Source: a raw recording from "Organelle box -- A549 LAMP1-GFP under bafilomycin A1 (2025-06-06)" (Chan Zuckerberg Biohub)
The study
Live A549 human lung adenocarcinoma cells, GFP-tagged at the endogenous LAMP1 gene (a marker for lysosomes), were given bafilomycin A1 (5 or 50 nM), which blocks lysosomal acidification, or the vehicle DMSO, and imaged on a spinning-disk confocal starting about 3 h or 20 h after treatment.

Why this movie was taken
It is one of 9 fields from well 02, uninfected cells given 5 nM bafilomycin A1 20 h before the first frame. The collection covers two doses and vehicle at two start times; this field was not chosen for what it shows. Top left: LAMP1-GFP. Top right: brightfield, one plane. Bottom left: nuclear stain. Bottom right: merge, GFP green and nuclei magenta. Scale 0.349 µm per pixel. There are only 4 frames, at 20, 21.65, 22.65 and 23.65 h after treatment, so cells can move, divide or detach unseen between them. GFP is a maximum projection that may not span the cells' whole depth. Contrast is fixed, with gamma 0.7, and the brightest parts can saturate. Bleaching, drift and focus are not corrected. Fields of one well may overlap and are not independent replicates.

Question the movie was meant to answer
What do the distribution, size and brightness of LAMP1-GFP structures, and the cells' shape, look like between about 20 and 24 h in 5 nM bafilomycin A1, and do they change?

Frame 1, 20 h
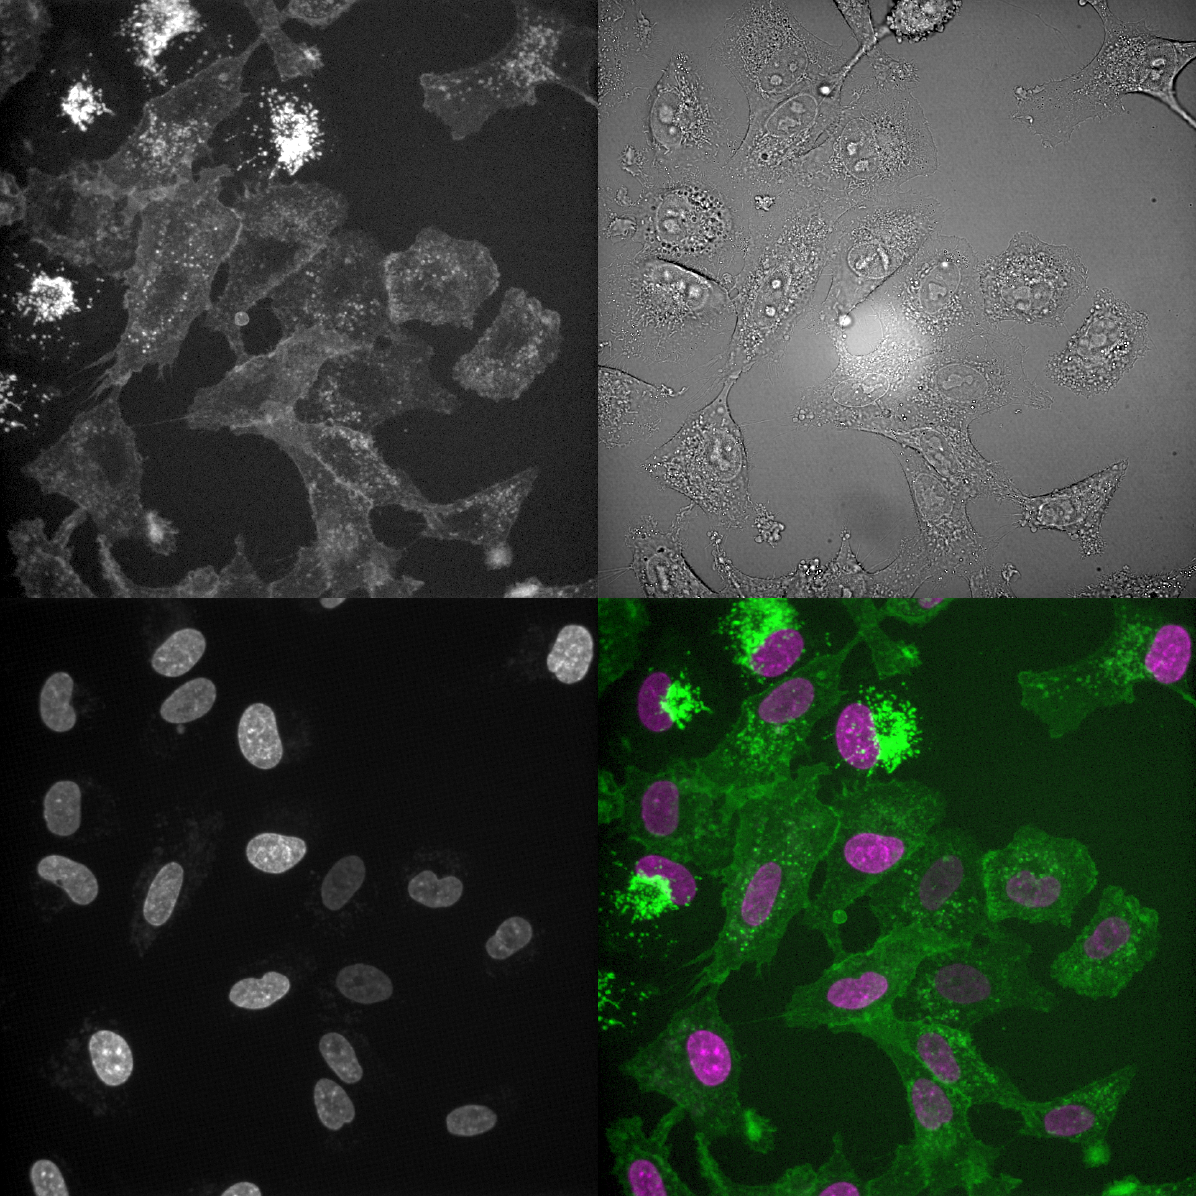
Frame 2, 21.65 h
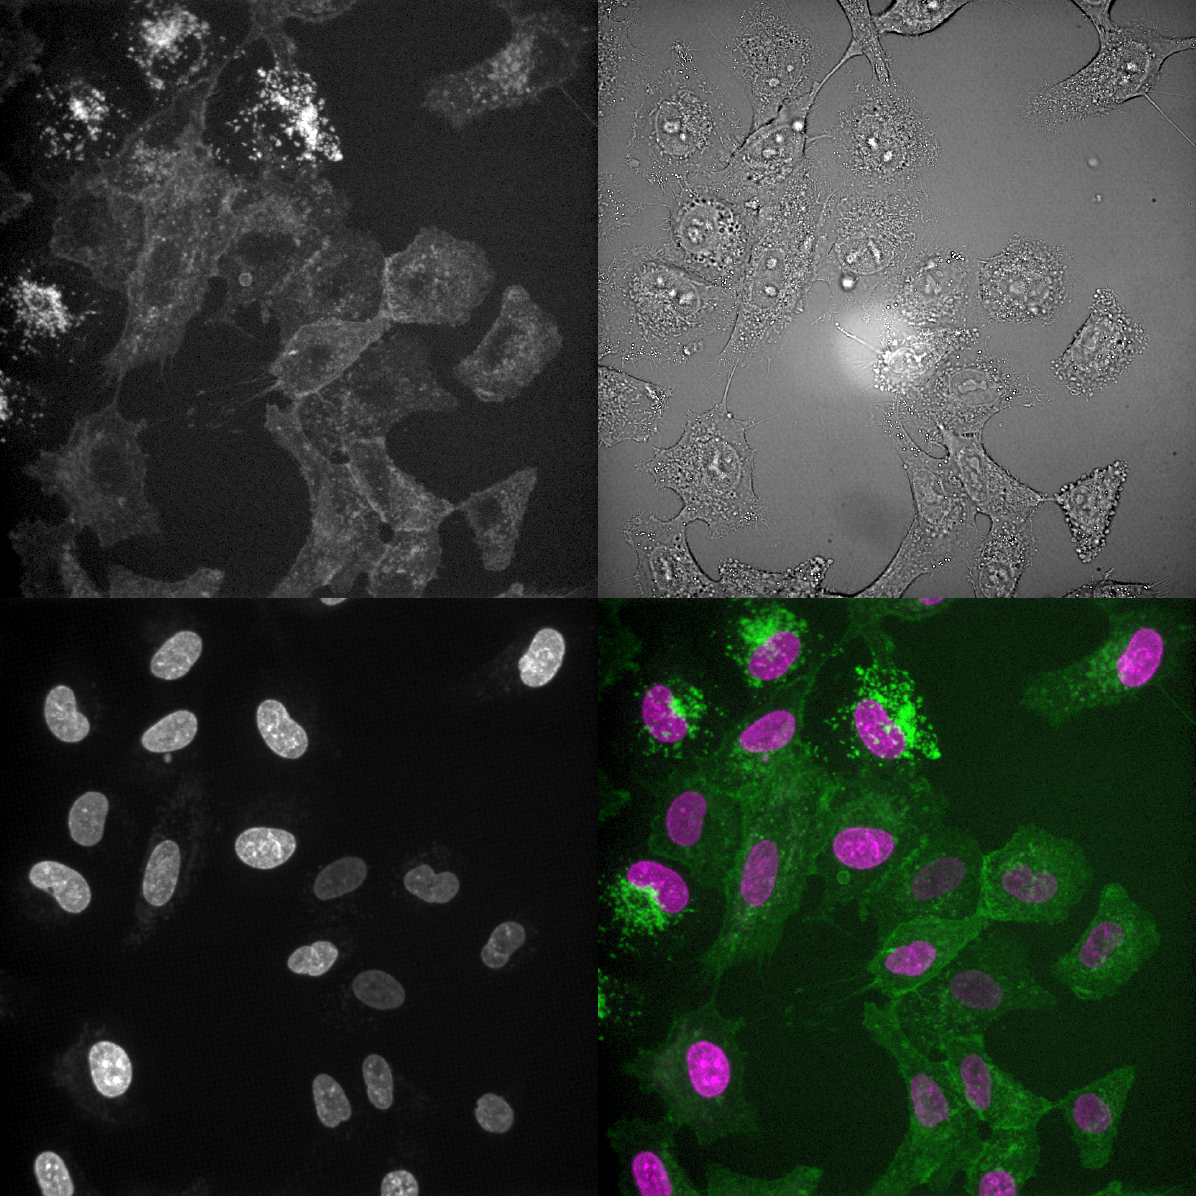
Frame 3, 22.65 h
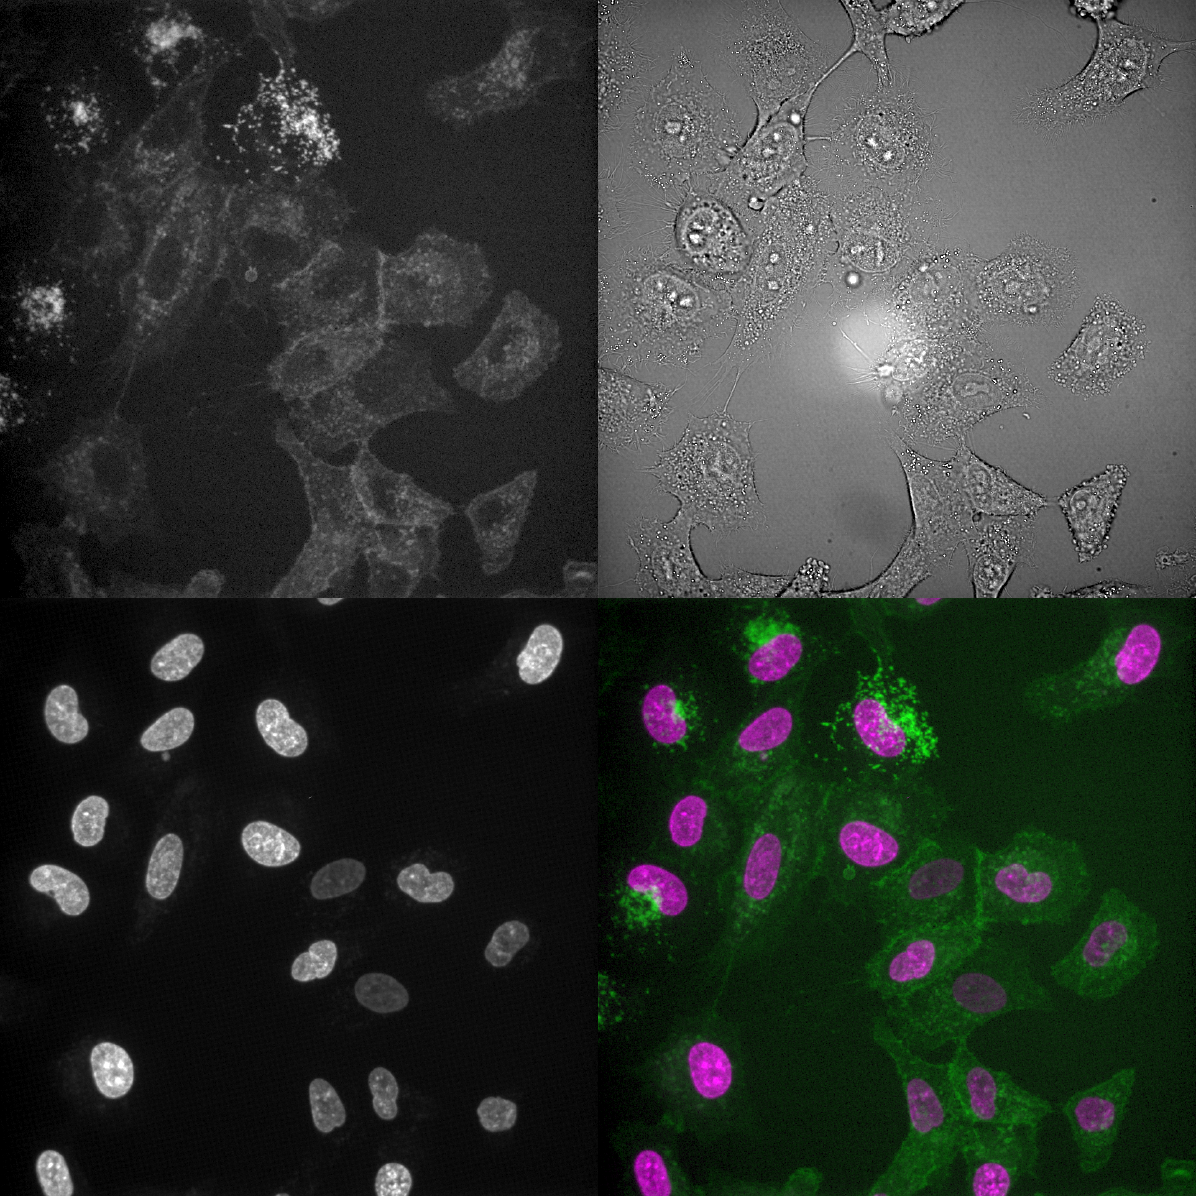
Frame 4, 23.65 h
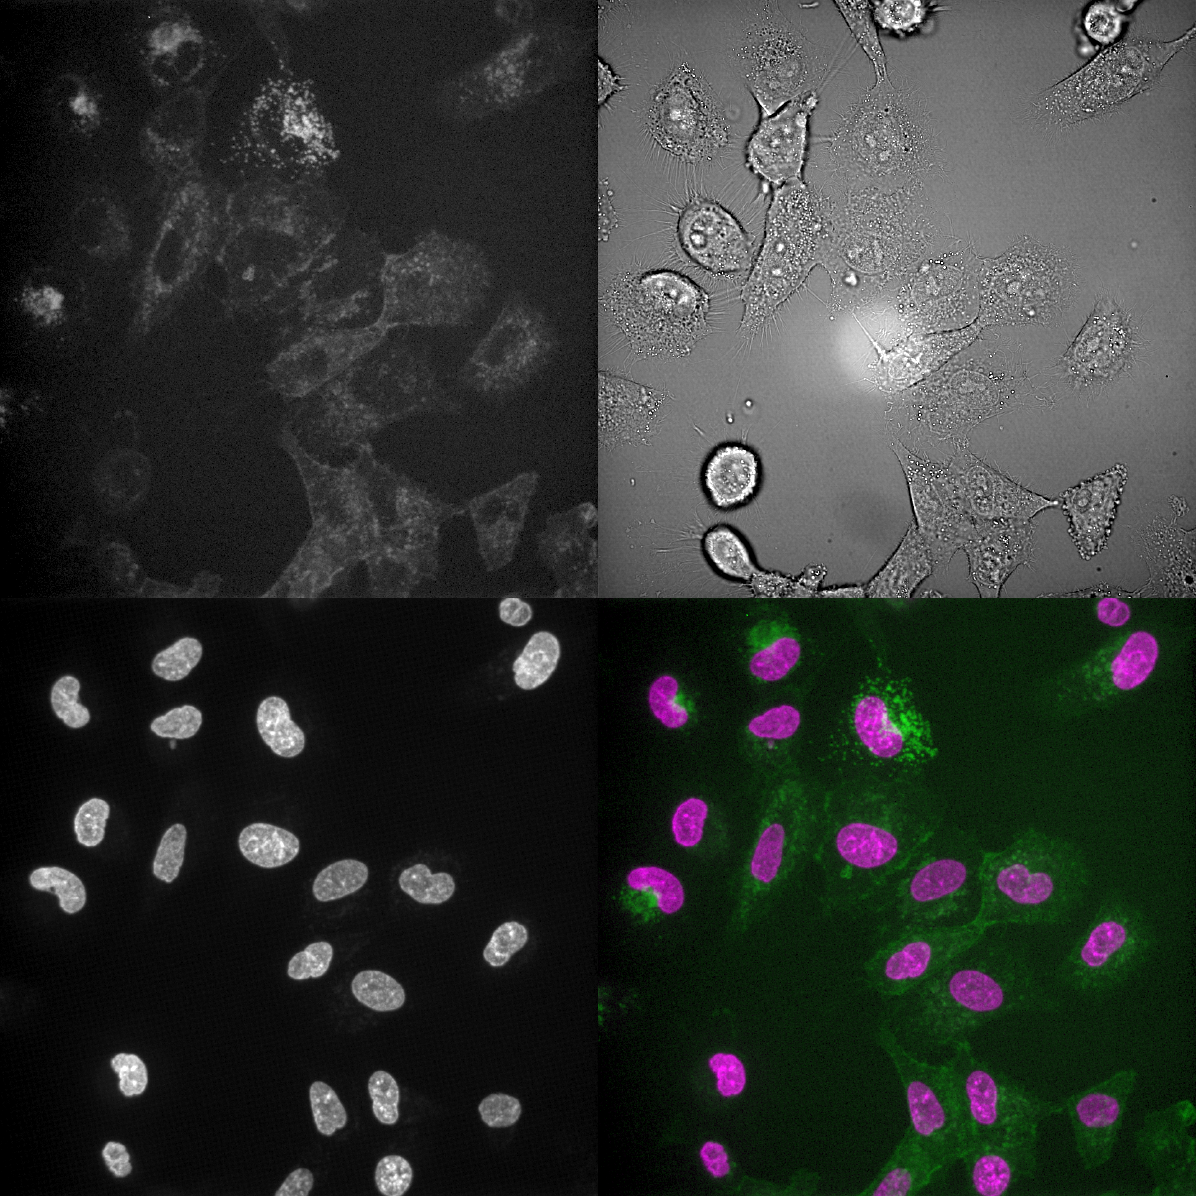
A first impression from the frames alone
Nuclear dye rises in abrupt, cell-specific steps, with the last step shared by neighbouring cells. Seen: several central and right-hand nuclei stay faint from 20 to 22.65 h, then are clearly brighter at 23.65 h, while already bright nuclei change little. The two faintest are near neighbours and look equally faint until the jump. The nucleus of the vacuolated cell brightened earlier, between 21.65 and 22.65 h. Known: live DNA dyes can be exported by ABC transporters such as ABCG2, and A549 contains dye-excluding cells. Inference: slow dye equilibration should give a gradual rise, so a late, local jump suggests that dye export failed (ATP loss, pump inhibition or photodamage), that membranes became leakier, or that chromatin became more accessible. The grouping could reflect sister cells that share high efflux activity. Vehicle nuclei also brighten, so the step is not specific to the drug.

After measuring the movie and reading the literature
Dim nuclei suddenly take up more dye
In living lung cancer cells, some nuclei stay dim with a DNA dye and then brighten up to about threefold between two images while neighbours barely change, in vehicle and drug fields alike; failing dye exclusion would explain it, but no pump, permeability or light-damage test was made.

Nothing here tests why the nuclei brighten. Deciding needs an efflux inhibitor, an impermeant dye, unlit fields and frequent imaging. The proxies available came out unhelpful: extra light in overlapping fields does not predict jumps consistently, and jumping does not predict nuclear collapse (14 of 76 jumpers, 7 of 48 others).

The brightening itself is real. In the main field 11 of 18 tracked nuclei gain more than 1.35-fold in integrated dye within one interval at stable area, 7 of them more than 1.8-fold. The two faintest change about 1.2-fold in 2.65 h and then 2.9- and 3.4-fold in the last hour, while the bright half hardly moves. Background is flat, edges do not sharpen, and texture matches steady nuclei of equal brightness. Four other nuclei, imaged again in an overlapping field, repeat their curves. Projection or focus is therefore unlikely to produce a threefold change beside unchanged neighbours, but the record does not say whether the nuclear channel is a projection, and frames are 1-1.65 h apart, so the true speed is unknown.

The reader's account needs narrowing. Left-hand nuclei jumped earlier; the vacuolated cell rose over two intervals; shared timing among neighbours is not significant (p=0.39). In main, jumpers are mostly initially dim (8 of 9 against 3 of 9), but over six movies this is weak (42 of 60 against 34 of 64). Convergence on a ceiling is clear in main and not in every movie.

All five other movies have jumping nuclei, including 24 of 30 in DMSO, so bafilomycin is not required. The late form was seen only in drug fields, but with one field per other well this is not a drug effect. In two fields most nuclei rise together (22/35 and 17/22 accelerate), which points to a field-wide component.

I favour declining dye exclusion in individual cells, at about 55%. Seven of 18 main nuclei, all dim, accelerate, unlike uptake at a fixed rate. Export failure, leak and channel entry cannot be separated. Differing equilibration rates remain a serious rival (27%); 0 of 17 DMSO 20 h nuclei accelerate. GFP dims and many vehicle cells round, so stress is present, but its role is inferred.

The nearest paper opened, PMC5113006, describes an ABCG2-linked dye-low fraction in A549 by flow cytometry and modelling. What remains new is only following the same nuclei from dim to bright. The practical lesson: nuclear brightness in this dataset should not be read as DNA content.

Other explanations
1. Ordinary slow dye equilibration with different cell rates: about 27%. For: most nuclei creep up and dim ones rise most in main. Against: 7/18 main nuclei accelerate. Four frames cannot exclude a smooth steep rise, and DMSO 20 h (12/17 jump first, none accelerate) fits it well.
2. Field-wide change in dye availability, handling, temperature or excitation between frames: about 8%. For: synchronous rises in DMSO 20 h interval 1 and in 50 nM and 5 nM 3 h. Against in main: last interval 0.65 vs 0.05 doublings/h in faint and bright halves.
3. Dye entry through channels or leak rather than lost export (PMC7948979): not distinguishable, inside the leading class. Gross rupture is unlikely for the main central cells, still spread at frame 4, but no impermeant dye was used.
4. Focus, projection or display: about 4%. Against: neighbours unchanged, edges not sharper, texture equal, area stable. Not fully closed: whether the nuclear channel is one plane or a projection is not stated.
5. Chromatin accessibility: about 4%. Against: relative texture and area unchanged while signal triples; accessibility itself was not measured.
6. DNA replication: <1%; 3x in 1 h exceeds a doubling.
7. Release of dye from cytoplasm: about 2%; ring signal does not fall (24.5/24.5/26.3/28.2 for one faint cell).
8. Bafilomycin needed: contradicted by 24 of 30 DMSO nuclei jumping; an effect on timing cannot be judged from one field per other well.

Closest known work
Nearest: PMC5113006 (opened, passages only). Same: A549; dye-low cells, an 18-20% Hoechst side population correlated with ABCG2, dynamic, assessed with fumitremorgin C. Different: flow cytometry and simulation; individual cells were not followed over time. Left as new: time-lapse of the same nuclei going from dim to bright, mechanism unknown.
PMC6123973 (opened, passages). Same: integrated Hoechst per live cell over 3 h, efflux fluctuations noted. Different: H322, uptake to saturation, no late steps in passages read.
PMC7948979 (opened, passages). Same: rapid nuclear dye uptake in living cancer cells. Different: Hoechst 33258, cervical cells, imposed Ca2+/KCa3.1 trigger.
PMC11468280 (opened, passages). Same: Hoechst live imaging and toxicity. Different: low dose, 4x; no steps in passages read.
PMC3599614 (opened, passages). Same: Hoechst time-lapse. Different: neurons, viable for 6 h; no steps in passages read.
PMC3003952 (not opened): ABCG2 and photosensitisers.
A last search found nothing closer.

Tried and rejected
Neighbour-shared timing: not significant in any movie (main p=0.39, 002002 p=0.07). LAMP1-GFP as predictor: null in six movies. Double exposure from field overlaps: main p=0.005 in one grid orientation, 0.43 in the other (rise to frame 3); 002002 p=0.05 for first rise only in the other orientation; DMSO 20 h opposite, p=0.015; others null; orientation unresolved. GFP-dimming map as dosimeter: confounded by cell cover and left-edge clipping. Dye vs later shrinkage: rho -0.67 with a fixed threshold fell to -0.34, p=0.17, with per-nucleus outlines; all six negative, only 50 nM significant (p=0.016). Jumpers vs collapse: 14/76 vs 7/48. Texture rise 0.19 to 0.42: edge effect, gone in eroded cores. Earlier draft's 'confined to initially dim nuclei' and 'common ceiling' dropped as general claims. DMSO 20 h: 9 of 12 jumpers later lose >10% of integral in an interval.

